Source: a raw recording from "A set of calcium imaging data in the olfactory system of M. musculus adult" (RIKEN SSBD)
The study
The authors use in vivo two-photon GCaMP imaging at successive stages of the adult mouse olfactory system (sensory neuron cell bodies, their axon terminals in glomeruli, mitral/tufted cells) to compare activity during nasal airflow and during odors.

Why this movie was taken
It is one of a series of short scans of the dorsal olfactory bulb in an anesthetized mouse, recording ongoing activity with no odor listed. GCaMP3 (brighter when calcium rises) reports mitral/tufted cell dendrites in glomeruli. Both panels show the same 509 x 56 µm strip, 0.66 µm per displayed pixel. Top: fluorescence in gray, lightly smoothed. Bottom: dF/F after a 5 µm blur; black no change, red to yellow to white increases, blue to cyan decreases. The reference is the mean of the whole movie, so blue means below that mean, not necessarily inhibition. Detector offset was not subtracted, and motion and bleaching were not corrected. 120 frames, 0.061 s apart, 0.0 to 7.3 s. Sniff times are unknown and no breathing trace is supplied; whether airflow was natural or artificial is not stated for this file.

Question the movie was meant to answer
Without a listed odor, does calcium in mitral/tufted cell dendrites change over these seconds and, if so, where and with what timing?

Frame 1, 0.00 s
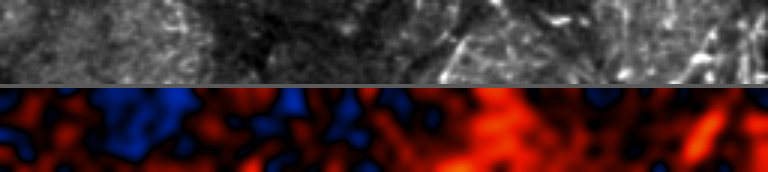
The strip crosses the glomerular layer of the olfactory bulb, where GCaMP3 fills mitral/tufted cell dendrites. Rounded patches of fine neuropil are probably glomeruli in which apical tufts branch. Brighter linear processes beside them are probably dendritic trunks, and the dim gaps are probably periglomerular cell bodies or unlabelled tissue. In the mouse, sensory axons expressing the same odorant receptor converge on a glomerulus and release glutamate onto these tufts. Local interneurons shape the response, and sister cells sharing the glomerulus tend to be driven together. Dendritic calcium rises through voltage-gated channels and glutamate receptors. Even without odor, airflow can drive mechanically sensitive sensory neurons, and the bulb has its own rhythms, so the scan asks whether each glomerulus fluctuates and whether they do so together.

At the start the glomeruli are already in different states. Dendrites in the one flanked by a bright oblique trunk sit above their movie mean across much of the tuft, suggesting shared activity, while the large glomerulus across the dim gap sits modestly below its own. A thin process in the trunk-rich region at the opposite end is also raised, though slight tissue movement could brighten so narrow a structure. One frame cannot tell whether calcium is rising or falling.

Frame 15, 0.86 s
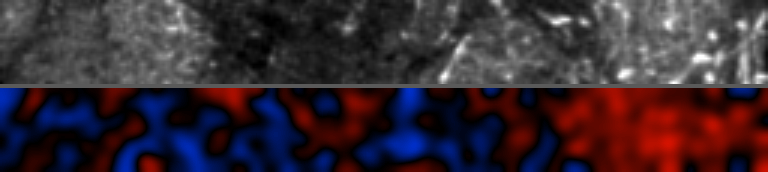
The gap-side dendrites of the large glomerulus pulse as a unit through this first second. They are high at 0.06, 0.43 and 0.80 s and low near 0.25 and 0.64 s, while dendrites beyond a faint seam change much less, so the patch may hold two neighbouring glomeruli. The trunk-flanked tuft is raised at the start and again near 0.34 and 0.74 s, each later high about a frame before the gap-side one. A repeat every 0.37 s fits breathing: in other anesthetized mice sniffs come about every 0.41 s and most glomeruli lock to them without odor (PMC7378796). GCaMP3 in mitral/tufted tufts blunts such cycles but still carries them (PMC4429559). Three cycles are few, and tissue pulsation remains possible.

The trunk-rich glomerulus keeps different timing, rising across most of its neuropil only at 0.80-0.86 s. Its thin bright process fades from about 20% above its mean to under 10%, slow enough for calcium clearing, though a focal drift could do the same.

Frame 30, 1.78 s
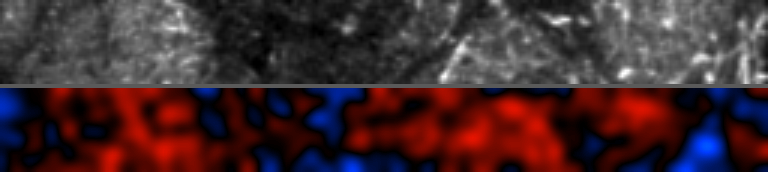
The gap-side and trunk-flanked glomeruli keep pulsing, now over five cycles. Gap-side mitral/tufted dendrites are low at 0.92 s, high at 1.10-1.17 s, low at 1.35 s, high at 1.47-1.53 s and rising again now, with the changes mostly stopping at the seam. The trunk-flanked tuft does the same about a frame earlier, with highs at 1.04, 1.47 and 1.78 s. A fixed offset between two tufts at one rate fits airflow-driven input reaching them at different phases of a breath. No breathing trace confirms that, and tissue moving at the same rate is still to be excluded.

The trunk-rich glomerulus does not follow this beat closely. Its first elevation is gone by 0.98 s and its neuropil stays mostly low until 1.41 s. It then rises across most of the tuft from 1.53 to 1.78 s, to about 8% above its mean at 1.66 s while the other two are near or below theirs. A quarter-second, glomerulus-wide rise makes shared calcium entry into sister cells plausible. The bright process beside it is low throughout, so the whole end of the strip did not brighten.

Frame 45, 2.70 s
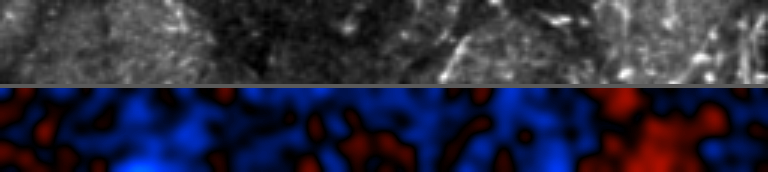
The gap-side dendrites continue their beat, with highs at 1.84, 2.21 and 2.58 s and lows at 2.02, 2.39-2.45 and 2.70 s. The cycles differ in size: the high at 2.21 s barely passes the mean, while the low near 2.4 s is among the deepest so far. Uneven cycles at a regular interval fit sensory drive that varies from breath to breath, although depth movement could vary too. The trunk-flanked tuft keeps the same rate slightly ahead, weakly raised at 2.09 s and clearly at 2.45-2.52 s.

A small spot in the dim tissue beside that tuft gives the strongest local signal. It climbs steadily from 1.84 s to about 50% above its mean at 2.09 s and is mostly gone by 2.21 s. A rise built over several frames is unlike detection noise, so calcium in a fine dendrite is plausible, though a process moving into focus could look the same and low baseline fluorescence exaggerates the size.

The trunk-rich glomerulus is low from 2.09 to 2.33 s and has only just become raised.

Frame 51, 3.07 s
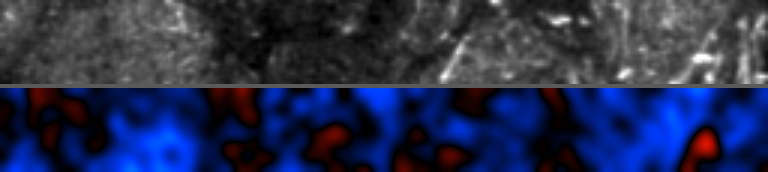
The trunk-flanked tuft passes through another beat, with the gap-side glomerulus one frame behind. Its dendrites rise above their mean at 2.76 s, peak across most of the tuft at 2.82 s and return below it by 3.01 s; the gap-side dendrites, low at 2.76 s, peak at 2.88 s and are well below by 3.07 s. This order repeats that of most earlier cycles, so the lag is probably a stable property of the two glomeruli, such as sensory input arriving at different phases of a breath, rather than irregular tissue pulsation.

The trunk-rich glomerulus stays raised until 2.88 s, about 0.2 s in all, then falls to about 8% below its mean. As its neuropil dims, one bright process there does the opposite, climbing steadily from slightly below its mean at 2.70 s to more than 10% above it. A nearby bright spot does not brighten with it, so a dendritic calcium rise is more likely than general movement into focus, though depth shifts of a single process cannot be excluded.

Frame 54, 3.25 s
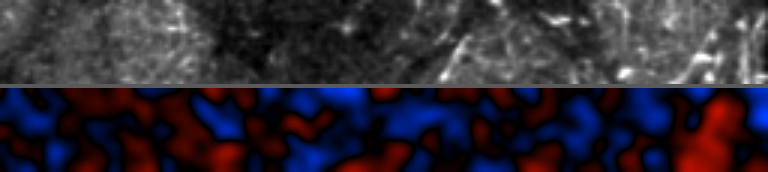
The bright process at the trunk-rich end continues its slow rise while the neuropil around it is at its lowest so far, near 9% below its mean at 3.13 s. It is about 10-15% above its own mean, and by 3.25 s the raised zone spreads along the oblique process and its surroundings. This is the process that glowed at the start of the movie, and it brightens now without moving sideways, so slow calcium entry into one mitral/tufted dendrite is plausible; a shift in depth is not excluded.

The trunk-flanked tuft rises on schedule, crossing its mean by 3.13 s and peaking at 3.19 s, 0.37 s after its last high. The gap-side dendrites are at a deep low at 3.13 s and recover to just above their mean by 3.25 s, again later than the trunk-flanked tuft. At 3.13 s the raised band extends into the dim tissue beside that tuft, so some signal reaches beyond its border, but the same beat has now recurred often enough to call it a rhythm.

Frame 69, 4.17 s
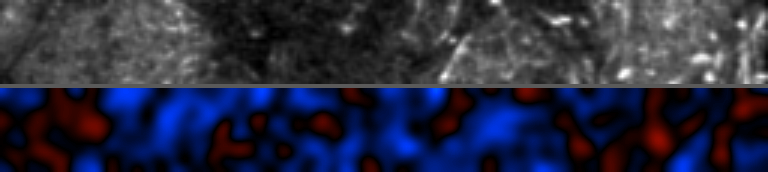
The gap-side and trunk-flanked glomeruli share one rhythm with a steady offset. The gap-side dendrites are low at 3.44 s, high at 3.62 s, low at 3.80 s, high at 3.99 s and low again now; the trunk-flanked tuft peaks first each time, at 3.50 s and near 3.90 s. The lag is only about a fifth of a cycle, so at some moments one tuft is high while the other is low, as at 3.68 and 3.86 s. That rules out a field-wide brightness change. Inputs timed to different phases of a breath would produce it: in other anesthetized mice, glomeruli and their output cells lock to sniffing without odor, and tufted and mitral cells prefer different phases (PMC7378796).

The trunk-rich glomerulus is less regular, weakly raised near 3.3 and 3.65 s and low from 3.80 to 3.99 s. Its bright process reaches its high near 3.37 s, about 17% above its mean, and fades gradually to its mean by 3.74 s. A smooth rise and fall over about a second, with no shift or widening, suits calcium in one dendrite.

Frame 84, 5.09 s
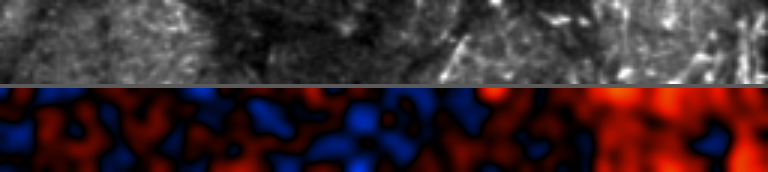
The glomerulus at the trunk-rich end begins a broad rise that makes shared calcium entry into its mitral/tufted dendrites plausible. Its neuropil is near its mean at 4.91 s, weakly raised at 4.97 s and about 7% above it across most of the tuft by 5.09 s, with a fairly sharp glomerular border. That rivals the rise at 1.66 s. A trunk at the very end of the strip brightens too, intermittently from 4.72 s and by about 25% at 5.03 s. Trunk and tuft rising close together could belong to the same cells, but sister processes or a focal shift are also possible.

The faster rhythm continues beneath this. The gap-side dendrites are high near 4.33, 4.66 and 5.03 s and low near 4.51 and 4.85 s. The trunk-flanked tuft is weakly raised at 4.29 s and clearer at 4.60 and 4.97 s, keeping its lead of about a frame. The trunk-rich tuft was low at the first two gap-side highs but is rising at the third, so the two are not simply opposed.

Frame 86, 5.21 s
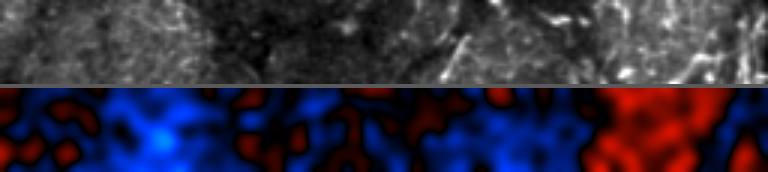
The trunk-rich glomerulus reaches its highest point of this rise. Its mitral/tufted dendrites average about 8% above their mean at 5.15 s and 6% at 5.21 s, nearly continuous across the tuft and ending sharply at its border. The lower oblique process brightens by up to about 20% at the same time, and the vertical trunk at the strip's end, though past its high, is still above its mean in its lower part. Tuft and some trunks are therefore active together, which fits shared drive to sister cells whose dendrites run through this region. The upper trunk and the margin between trunks fall to or below their means, so the whole end of the strip has not simply brightened.

The other glomeruli reach the expected low of their rhythm. Gap-side dendrites drop within one frame and are about 8% below their mean at 5.21 s, 0.36 s after their last low, and the trunk-flanked tuft is modestly low. The drop again stops at the seam. Lows are measured against the movie mean, so they do not show inhibition.

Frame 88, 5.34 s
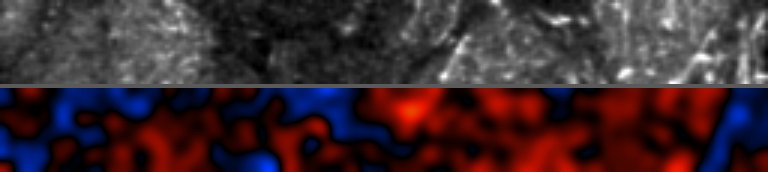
The trunk-rich glomerulus holds its elevation through another two frames. Its mitral/tufted dendrites are still about 7% above their mean at 5.28 s and about 3% at 5.34 s, having been raised since 4.97 s. The lower oblique process stays bright with them, while the end trunk returns to its mean by 5.34 s. An elevation this long outlasts one cycle of the beat in the other glomeruli, so it reads as a slower event in this glomerulus, probably calcium built up over more than one burst of input, with a slow focal drift as the alternative.

The trunk-flanked tuft meanwhile takes its next beat, patchily raised at 5.28 s and high at 5.34 s, and a small ring of neuropil across the trunk rises with it. The gap-side dendrites, still low at 5.28 s, follow only at 5.34 s and weakly. This is the same order, about one frame apart, seen in earlier cycles, so it is not a new wave of tissue motion. Dendrites beyond the seam do not join the gap-side rise.

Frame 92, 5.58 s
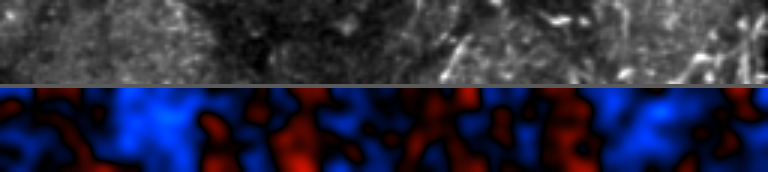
The slow rise in the trunk-rich glomerulus ends here. Its mitral/tufted dendrites stay weakly raised until 5.46 s, about 0.5 s in all, reach their mean at 5.52 s and are about 6% below it at 5.58 s. The lower oblique process fades over the same frames. Tuft and process declining together suit calcium clearing, although the last step of the fall is quick for GCaMP3 and may include a small focal change.

The other glomeruli fall through the next low of their rhythm. The trunk-flanked tuft is lowest at 5.52 s and the gap-side dendrites at 5.52-5.58 s, after a weak high at 5.34-5.40 s. The indicator allows such cycles: GCaMP3 decay constants near 0.15 s have been reported at high calcium, and in this layer it carries power at the breathing rate even before odor (PMC4429559). The gap-side fall stops at the seam again, with dendrites beyond it much nearer their mean, as two separate glomeruli would predict. None of the lows shows inhibition.

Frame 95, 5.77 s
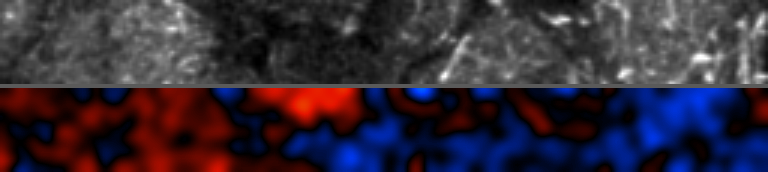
The gap-side glomerulus enters its next beat. Its mitral/tufted dendrites are below their mean through 5.64 s, rise above it across most of the tuft at 5.71 s and hold there at 5.77 s, one cycle after the last high. Dendrites beyond the seam rise only about 2%, so they scarcely share it. The trunk-flanked tuft takes only a weak high at 5.64 s, earlier as before.

The trunk-rich glomerulus stays low throughout, deepest at 5.71 s at about 9% below its mean. This low follows its half-second elevation and belongs to its slower swings, so opposite signs here need not mean that the tissue is tilting or that the two tufts are driven in alternation.

The strongest rise is in a patch along the strip's edge in the dim gap, about 10% above its mean at 5.77 s. The same patch was raised with or just after the gap-side highs at 0.80, 1.17 and 3.99 s, so it probably holds fine labelled dendrites, perhaps the rim of another tuft, rather than unlabelled tissue. Its low baseline exaggerates the change.

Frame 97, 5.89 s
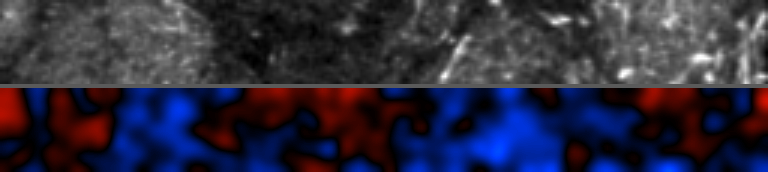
The trunk-flanked tuft falls as a unit into the low phase of its rhythm. Its mitral/tufted dendrites, near their mean at 5.77 s, are about 6% below it across nearly the whole tuft at 5.83 and 5.89 s, following lows at 5.21 and 5.52 s. Calcium clearing between airflow-driven bursts would leave such a ripple. The oblique trunk holds its position, and sideways shifts of the tissue are far too small to dim a whole tuft, so only movement in depth competes with calcium.

The gap-side dendrites follow a frame later, close to their mean at 5.83 s and low at 5.89 s. Their high therefore ended on time for this cycle and does not argue against calcium. Dendrites beyond the seam stay within about 1% of their mean, which supports two neighbouring glomeruli with separate input. The trunk-rich neuropil recovers from its deep low to a patchy state near its mean.

The edge patch in the dim gap stays raised and fades more slowly than the gap-side tuft. At 5.83 s weaker signal also spreads deeper into the gap.

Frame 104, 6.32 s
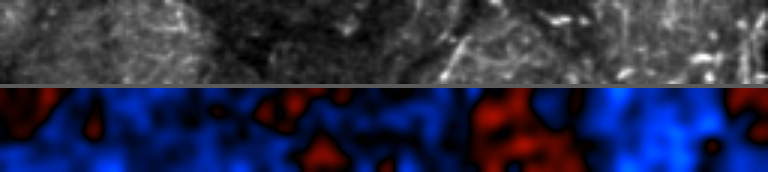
The gap-side glomerulus gives its largest beat so far. Its mitral/tufted dendrites are low at 5.95 s, raised by 6.07 s and about 9% above their mean across the tuft at 6.13 s, then back to their mean by 6.26 s. The rise stops at the seam, and dendrites beyond it are slightly low at 6.20 s. It arrives one cycle after the last high, so a stronger burst of sensory input on this breath could enlarge it without changing the interval. The edge patch in the dim gap brightens with it, as in earlier cycles, while most of the gap does not.

The trunk-flanked tuft stays mostly below its mean until 6.26 s, yet still beats: it recovers close to its mean at 6.01 s and becomes patchily raised at 6.32 s, on schedule. Its rhythm now rides on a lower baseline. That could reflect lower resting calcium, slow bleaching or a focal drift, and does not establish inhibition.

The trunk-rich neuropil recovers only briefly at 6.13 s and is about 9% below its mean now.

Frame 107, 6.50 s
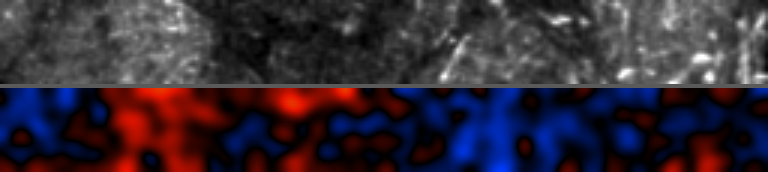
The gap-side glomerulus beats again, with a strong case for shared calcium entry. Its mitral/tufted dendrites, low at 6.32 s, are partly raised at 6.38 s, about 8% above their mean at 6.44 s and still raised at 6.50 s. At the high the rise stops abruptly at the seam, dendrites beyond it are about 3% below their mean, and most of the dim gap does not brighten. The dark notch at the seam looks sharper only because the tuft beside it brightens; the notch itself keeps its brightness, which argues against a shift in depth. The edge patch in the gap follows about a frame later.

This interval matches those of the whole recording so far, a rhythm near 2.8 Hz rather than a new series of highs. The trunk-flanked tuft, raised at 6.32 s, is low by 6.50 s. It is ahead in the same cycle rather than opposed. Airflow-driven input is the likely source, but no breathing trace shows it.

The trunk-rich neuropil recovers gradually from its low, close to its mean by 6.50 s.

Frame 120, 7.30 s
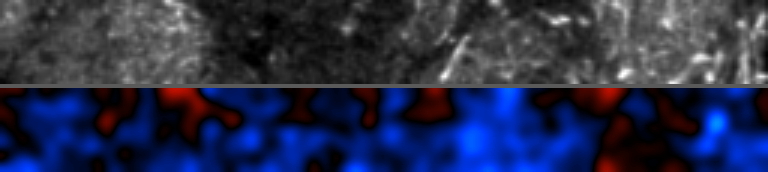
The gap-side glomerulus ends the movie with its largest beat. Its mitral/tufted dendrites are low at 6.69 s, high at 6.81 s, low at 6.99 s and about 11% above their mean at 7.18 s. That rise already fills the tuft at 7.12 s, ends sharply at seam and gap border, and is gone by 7.30 s. The fine texture brightens in place and the dendrites beyond the seam do not join, as expected if sister cells share a burst of input.

This is the twenty-first high since 0.06 s, a steady 2.8 Hz. The trunk-flanked tuft keeps that rate, high at 6.75 s and weakly recovering at 7.06 s, about 0.07 s ahead; it ends about 8% below its mean. The tissue also sways sideways at this rate, but by only a few hundredths of a micrometre, far too little to cause the signal. The sway suggests breathing as the common source. Depth movement is less well constrained.

The trunk-rich neuropil is raised at 6.56-6.63 s, low at 6.87 s and near its mean at the end, so the final low is not strip-wide. The gap-side tuft shows no downward drift, which argues against strong general bleaching.

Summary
Each olfactory bulb glomerulus gathers sensory axons expressing one odorant receptor, whose glutamate can raise calcium together in the dendritic tufts of sister mitral/tufted cells. Here two glomeruli pulsed in GCaMP3 fluorescence through the whole recording, without any strip-wide activation.

The gap-side glomerulus beat at 2.8 Hz from the first frames, with 21 highs between 0.06 and 7.18 s, about 5% either side of its mean on average and up to 11% at the end. The trunk-flanked tuft kept the same rate about 0.07 s ahead, later on a lower baseline. Dendrites beyond a seam beside the gap-side glomerulus barely took part. The trunk-rich glomerulus fluctuated more slowly, with broad rises at 1.53-1.78 s and 4.97-5.46 s and only a weak 2.8 Hz component. One bright process there rose and faded over about a second around 3.4 s.

Airflow-driven input on each breath is the likely cause of the rhythm, blunted by GCaMP3. No breathing trace confirms it.

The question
Yes: without a listed odor, GCaMP3 fluorescence in mitral/tufted dendrites changes, in particular glomeruli and with a regular rhythm. It is strongest in the gap-side and trunk-flanked tufts, fills each to its border, and differs between them by about a fifth of a cycle. Calcium is the best reading. Sideways tissue movement at this rate is only a few hundredths of a micrometre, too small to matter, while dendrites beyond the seam and bright processes near the trunk-flanked tuft change by about 1% or less. Movement in depth cannot be fully excluded. Breathing is the probable pacemaker: anesthetized mice elsewhere sniff about every 0.41 s, and most of their glomeruli lock to it without odor (PMC7378796). GCaMP3 in this layer carries power at the breathing rate before odor (PMC4429559). Three other scans of this series also carry rhythms at 2.7-2.9 Hz. Whether the drive is mechanical or trace odor in the air cannot be told.

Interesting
First, the seam very probably divides two glomeruli: one side beats at 2.8 Hz throughout and the other hardly at all, although they lie side by side in the same plane. Receptor types may differ in sensitivity to airflow. Single-odor mapping and naris closure would test it.

Second, the trunk-flanked tuft leads the gap-side tuft by about 0.07 s in both halves of the movie. Sensory input could arrive at different phases of a breath, or the tufts could differ in their mix of tufted and mitral dendrites, which prefer different phases in other anesthetized mice (PMC7378796). I am confident of the lag, less so of the cause. Imaging sensory axons and mitral/tufted dendrites together, with a breathing trace and a calcium-insensitive marker, would separate these.

Third, the trunk-rich glomerulus follows a slower course. Its opposite signs to the gap-side tuft, as at 5.21 and 5.77 s, are no more common than chance over the movie. Its longest rise came with brightening of a nearby trunk and oblique process, so trunks and tuft may belong to the same cells. Confidence is low, because thin processes are sensitive to focus. Sparse labelling with fast volumetric imaging would follow single cells from trunk to tuft.

